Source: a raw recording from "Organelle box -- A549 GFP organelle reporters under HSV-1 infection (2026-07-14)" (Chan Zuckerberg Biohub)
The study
Live A549 human lung adenocarcinoma cells, each well carrying one GFP-tagged organelle marker, were left uninfected or given mCherry-tagged herpes simplex virus 1 (HSV-1) at MOI 3 and imaged on a spinning-disk confocal.

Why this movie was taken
It is one field of many (32 infected, 18 uninfected for this marker) in a collection surveying organelle reporters with and without virus; it was not chosen for any event. This well received virus. Top left: GFP, labelled EDC4 (P-bodies) by the archive, but the name is doubtful: the pattern matches ATG101 (autophagosome formation sites) on other plates, so lines may have been swapped. Top right: label-free phase. Bottom left: the virus's mCherry, which fills infected cells. Bottom right: Hoechst (DNA). Six frames at 0, 3, 6, 9, 12 and 15 h after virus was added; 0.351 µm per pixel. GFP is a maximum projection that may miss part of the cell depth; the other panels are single planes. Fluorescence has gamma 0.7 and fixed contrast, and bright parts can saturate. Bleaching, drift and focus are uncorrected. Cells may move, divide or detach unseen between frames.

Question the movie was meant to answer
Do the GFP pattern, cell shape, nuclei and viral mCherry signal change over 15 h after virus addition, and if so, when and in which cells?

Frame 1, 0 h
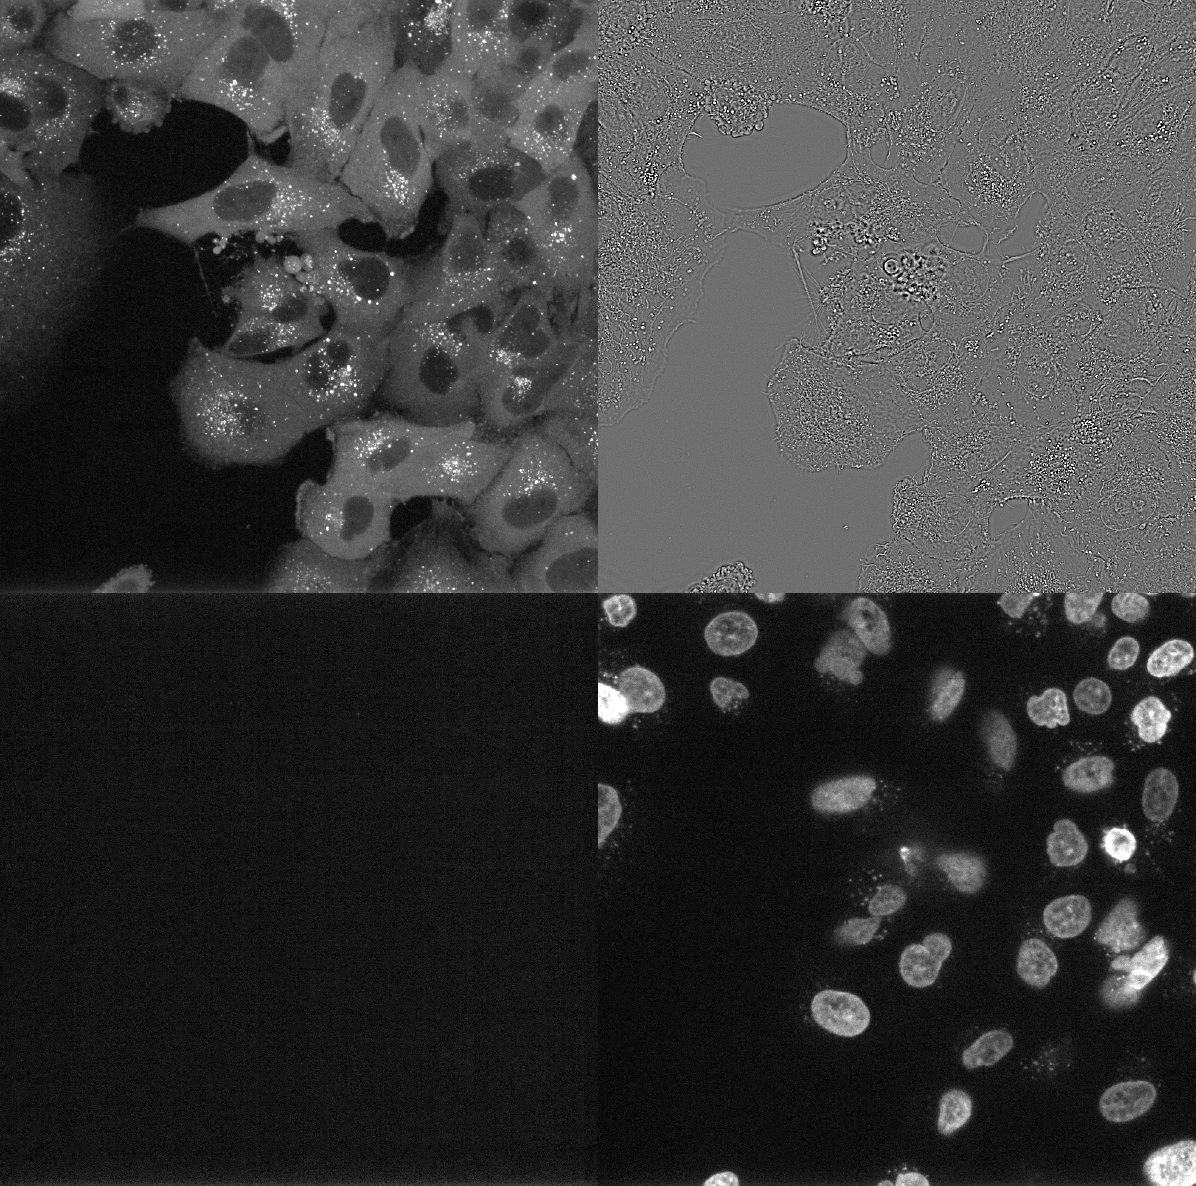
These A549 lung carcinoma cells are an uninfected-looking baseline: no cell shows mCherry above background, as expected at virus addition, since HSV-1 must first enter, deliver its genome to the nucleus and have the host transcribe it. At MOI 3, most cells should receive at least one infectious particle if the titre holds for A549, but not in synchrony.

The cells form a patchy epithelial sheet, spread flat with thin margins at the gaps. The GFP protein fills the cytoplasm, is largely excluded from nuclei, and concentrates in many puncta, often dozens per cell, clustered to one side of the nucleus. P-bodies, where EDC4 supports mRNA decapping, are usually fewer and more scattered. The clustering fits ATG101, part of the ULK1 complex that starts autophagosomes, somewhat better, but pattern alone cannot settle identity. HSV-1 could disturb either system: it degrades mRNA through vhs and restrains autophagy through ICP34.5.

Most nuclei are smooth ovals with textured chromatin, though some are lobed. A few compact, intensely Hoechst-stained nuclei and a cluster of rounded, blebbed material by the gap suggest some cells were already dying, too early to blame on viral replication. Faint cytoplasmic Hoechst specks are probably dye trapped in lysosomes, or mitochondrial DNA.

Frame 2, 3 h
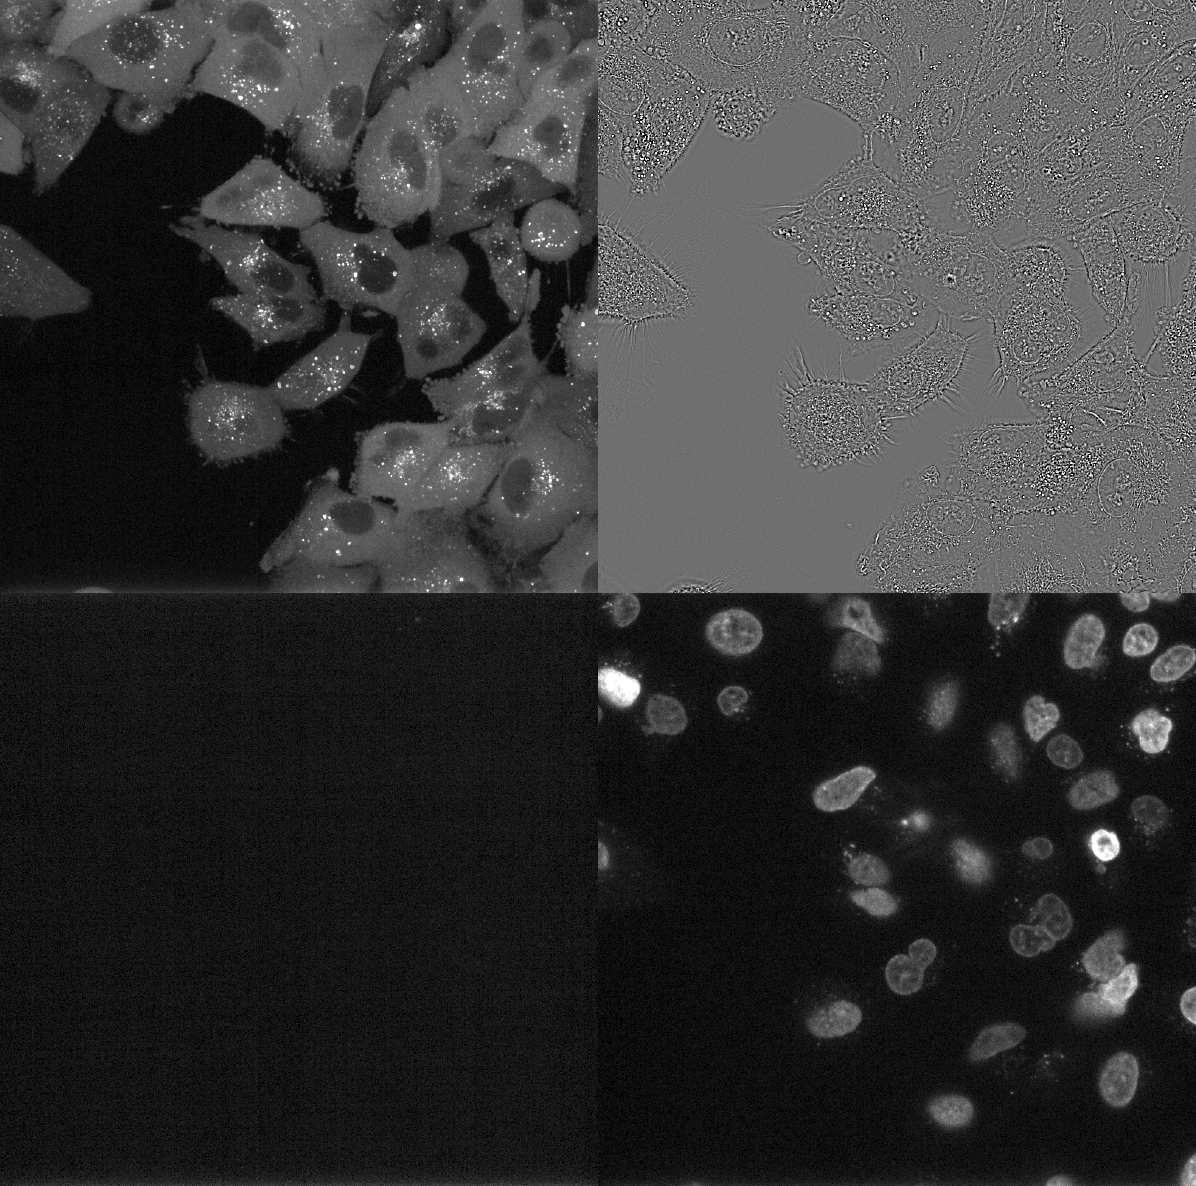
The cells have pulled in their margins before any viral reporter is detectable. The sheet has loosened, its cover falling from about 70% to 61% of the field: the gap has widened, new gaps separate neighbours, and the large spread cell at its far edge has drawn back to a narrow wedge. Many free edges bear fine spikes, most likely retraction fibres, left where adhesions hold as actomyosin contracts and the edge withdraws. One rounded cell has fibres trailing from it, and its nucleus is dim and uncondensed, which argues against mitotic rounding.

Uninfected cells in three sister fields do the opposite over the same interval, spreading to cover more of the field, so imaging and light alone are unlikely to explain the retraction. An early effect of the virus or its inoculum is more likely, though handling of this well is not excluded. In related alphaherpesviruses the US3 kinase dismantles actin stress fibres (PMC5850386); nothing here reports whether it acts.

No cell shows mCherry above background, but this does not exclude infection, since the reporter must be transcribed, translated and matured.

GFP puncta persist, still clustered near nuclei. Most nuclei keep their outlines; softer chromatin in some may just reflect shifted focus as cells thicken. The rounded blebbed material has mostly gone.

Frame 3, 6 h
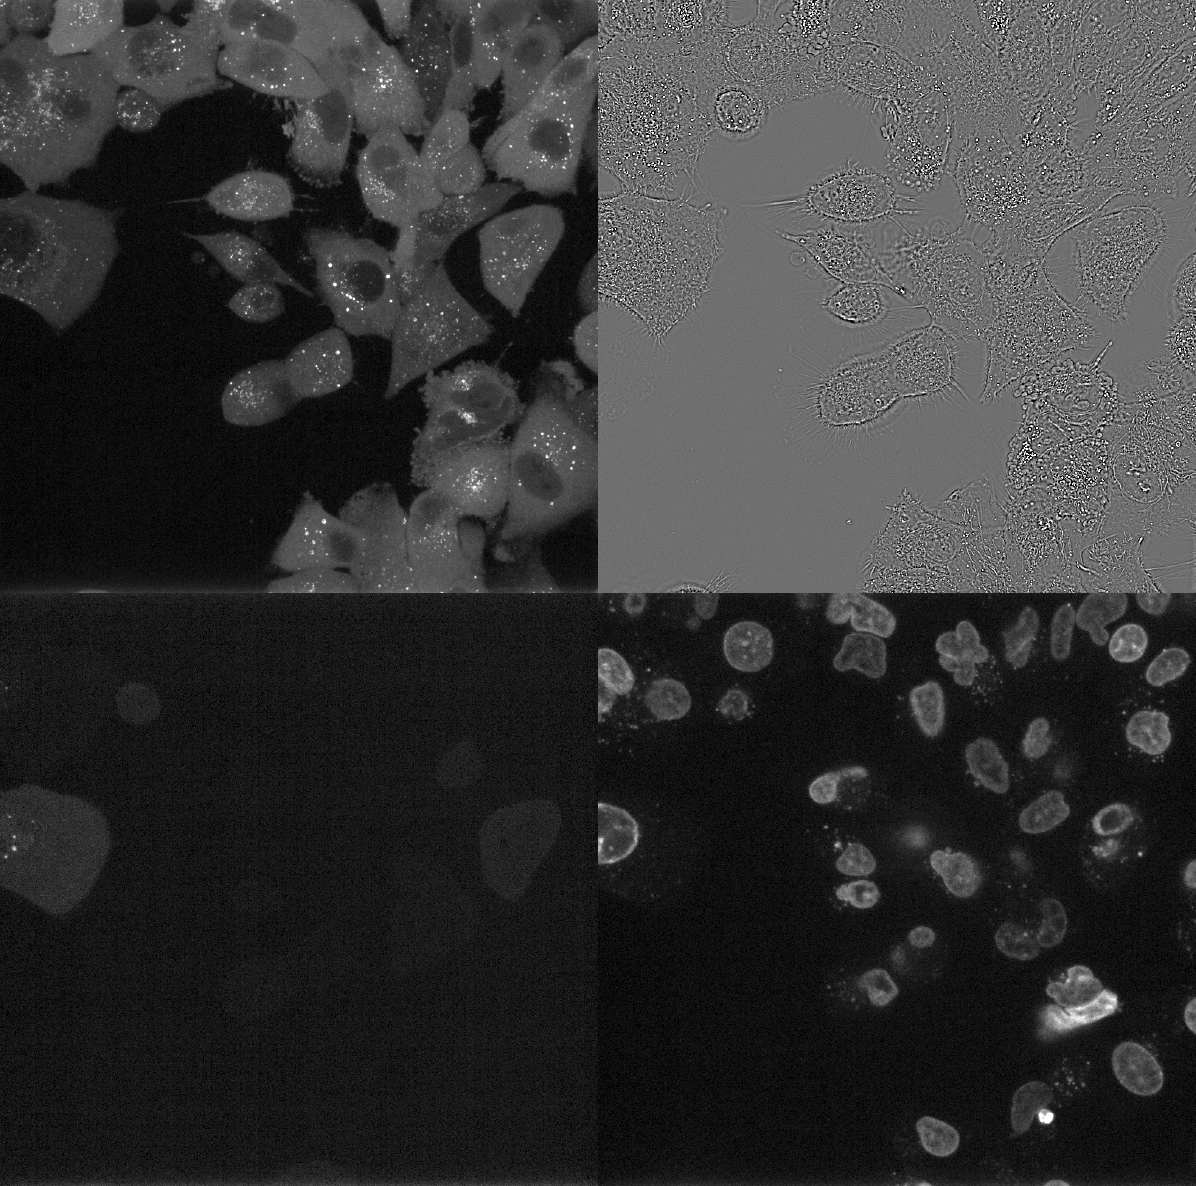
The virus is now expressing its genes. A few cells have filled with mCherry: most strongly the large cell across the gap, then, at about half its level, a teardrop-shaped cell on the other side and a small rounded cell by the upper sheet, with fainter signal in a few more. Such uneven onset fits unequal virus doses and asynchronous entry; in other cells, onset varied by more than 3 h even at MOI 5 (PMC5671993). Dark cells are not necessarily uninfected.

In the two clearest positive cells, Hoechst outlines the nuclear rim around a darker interior. In other cells HSV-1 replication compartments push host chromatin outward as they enlarge (PMC6832731), so this probably marks active replication. Similar rims appear in some dark cells, but are uncommon in uninfected fields at this time, so some dark cells may be infected and not yet reporting. Bright mCherry specks lie inside the large cell's nuclear outline, perhaps viral protein gathered at replication or assembly sites, or aggregates.

The large cell has spread broadly again while expressing mCherry, so its earlier narrowing was not irreversible viral rounding. The teardrop cell is probably the one that was rounded at 3 h, also respread. Cells within the gap instead narrow further, trailing retraction fibres. GFP puncta are small and dispersed in the teardrop cell and sparse in the large one, but the latter was already so at 3 h; several mCherry-dark cells keep tight clusters.

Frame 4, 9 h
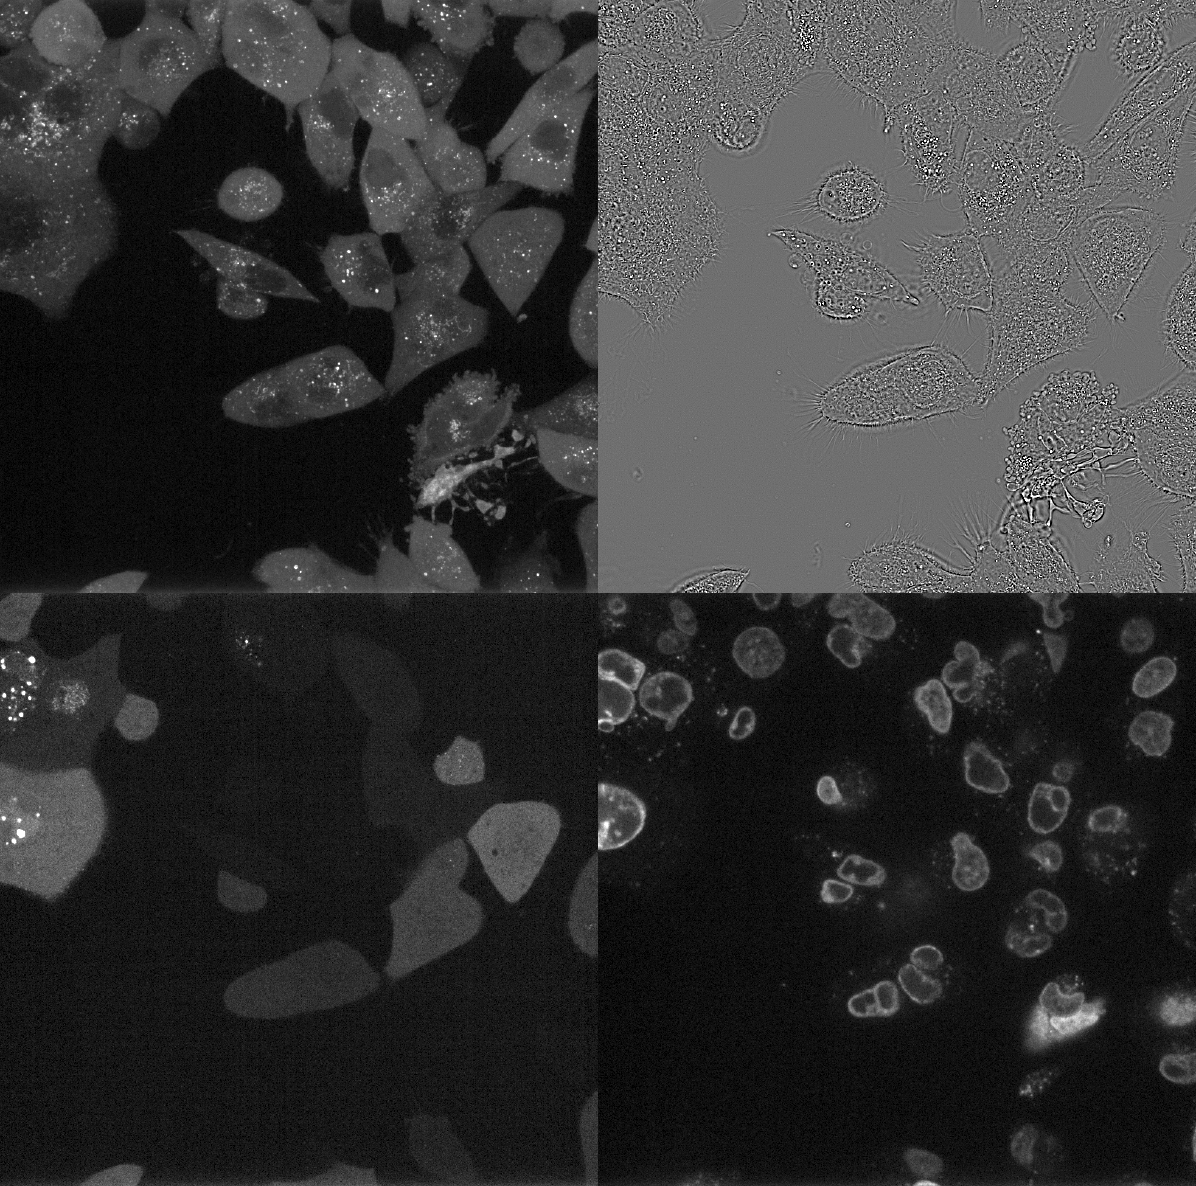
Viral gene expression has spread through much of the field: the large cell and the teardrop cell are about four and six times brighter in mCherry, and several cells that were dark or barely positive at 6 h now fill with it, consistent with slower progress from their initial infections. Mixed brightness persists, and some cells remain dark.

Bright mCherry specks lie within Hoechst nuclear outlines in the large cell and also in neighbours with weak cytoplasmic signal. If the tag is on a viral protein, they may be nuclear replication or assembly sites; aggregates are possible. Most nuclei that can be measured now have bright rims around dark compartments, while such rims stay uncommon in uninfected fields, strengthening the case for replication pushing chromatin aside.

The paired cells in the gap now share one smooth outline containing several nuclear profiles, perhaps from fusion, though overlap is possible. A neighbour with barely detectable mCherry rounds up. Another, mCherry-dark and intact at 6 h, collapses into ragged strands and is probably dying. The diffuse, intense Hoechst near it is not a sign of this collapse: it belongs with the adjoining ragged-edged cell and has been there since 0 h. GFP puncta persist, even clustering near nuclei in some positive cells, so infection has not uniformly dissolved them.

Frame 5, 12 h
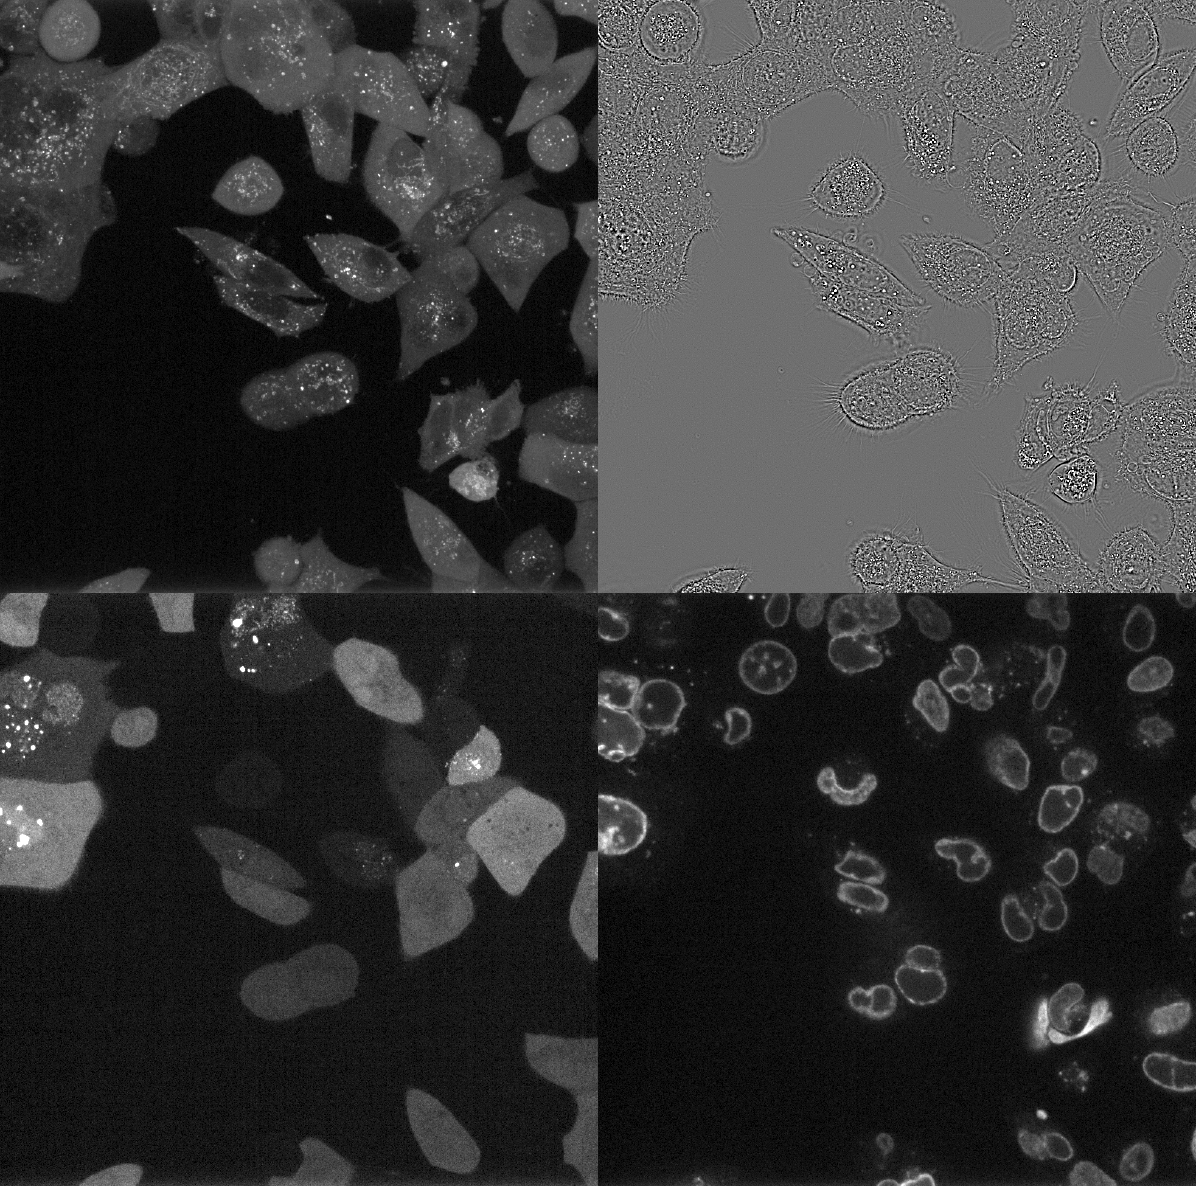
Infection is still spreading, and late starters are catching up: the elongated cell at the sheet's edge brightens about tenfold in mCherry within 3 h, and several lower cells follow. Delayed first infections could explain this; spread from early producers is becoming possible too. Several upper-right cells remain dark.

In the broad cell at the top of the sheet, mCherry specks have multiplied and enlarged in and beside its nuclei while its cytoplasm stays dim; its bright elongated neighbour has almost none. Brightness and speck formation are therefore partly separate, perhaps reflecting different infection stages or viral protein aggregation. Chromatin rims are sharper, and appear in most measured nuclei, including some in mCherry-dark cells. Since few nuclei in uninfected fields show them, these dark cells are probably infected but not yet reporting, although stress in this well could contribute.

The cell that rounded by 9 h is now angular, with a crescent nucleus and faint mCherry, so rounding was not terminal. In the bilobed gap pair, mCherry steps about 1.5-fold along a line between the lobes, which favours two touching or overlapping cells over fusion. The ragged strands are replaced by a compact, mCherry-dark body, supporting death; its lack of a clear nucleus adds little, since that cell has shown only Hoechst specks in this plane since 0 h. GFP puncta persist in infected cells.

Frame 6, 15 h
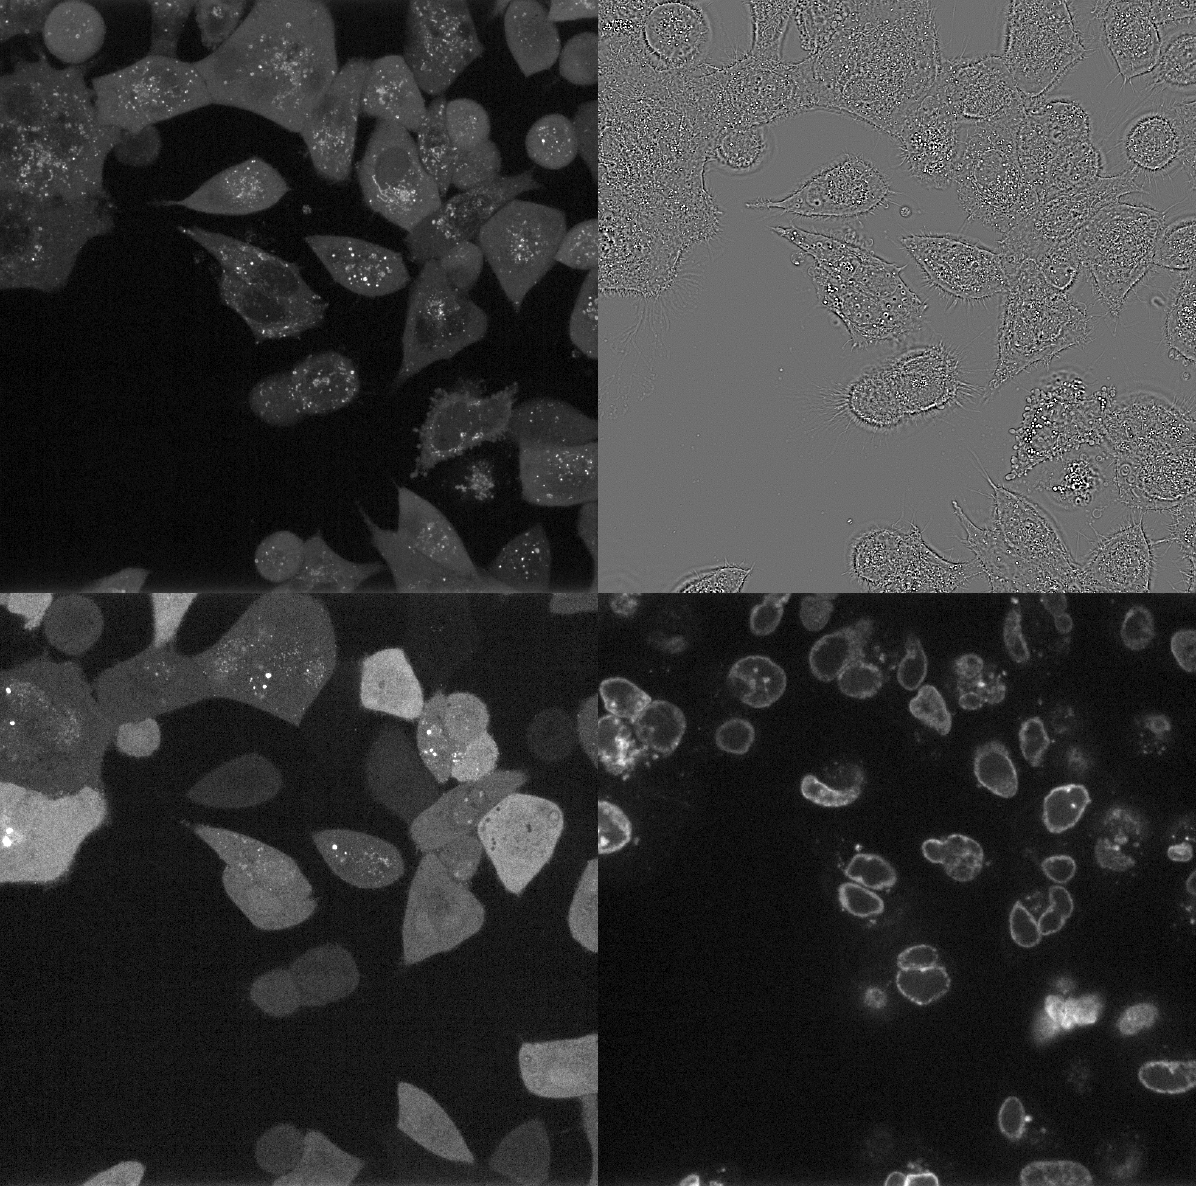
Viral expression now covers more than four-fifths of the cell area. The formerly rounded cell, now drawn out with a long tail, and the spindle-shaped cell below it have each become about three times brighter in mCherry. Two cells at the bottom have turned positive, and at the sheet's upper edge the cell bridging the broad cell and its sheet-edge neighbour has risen from near background to about three-quarters of their level. Delayed first infections or secondary spread could explain such late starts; fusion could share reporter too, but a brightness step remains beside the broad cell.

The cleft between two neighbouring gap cells has closed, and their mCherry has nearly evened out around two nuclei. Fusion is plausible, but the dimmer cell was already catching up while the cleft was open, and both have since brightened, so new expression may suffice. In the bilobed pair the step between lobes persists, again favouring two cells.

mCherry specks have thinned in the broad upper cell and in the multinucleate cell at the sheet's edge, where one nucleus has become a clumped Hoechst mass; this may be nuclear damage or a different focal plane.

The compact dying body has lost its diffuse GFP, leaving granules, so membrane rupture is probable. Its neighbour remains ragged, as it has been since 3 h, and keeps diffuse GFP. Both are mCherry-dark, so viral killing is unproven. GFP puncta persist in infected cells, becoming coarser in the spindle-shaped one with little change in number.

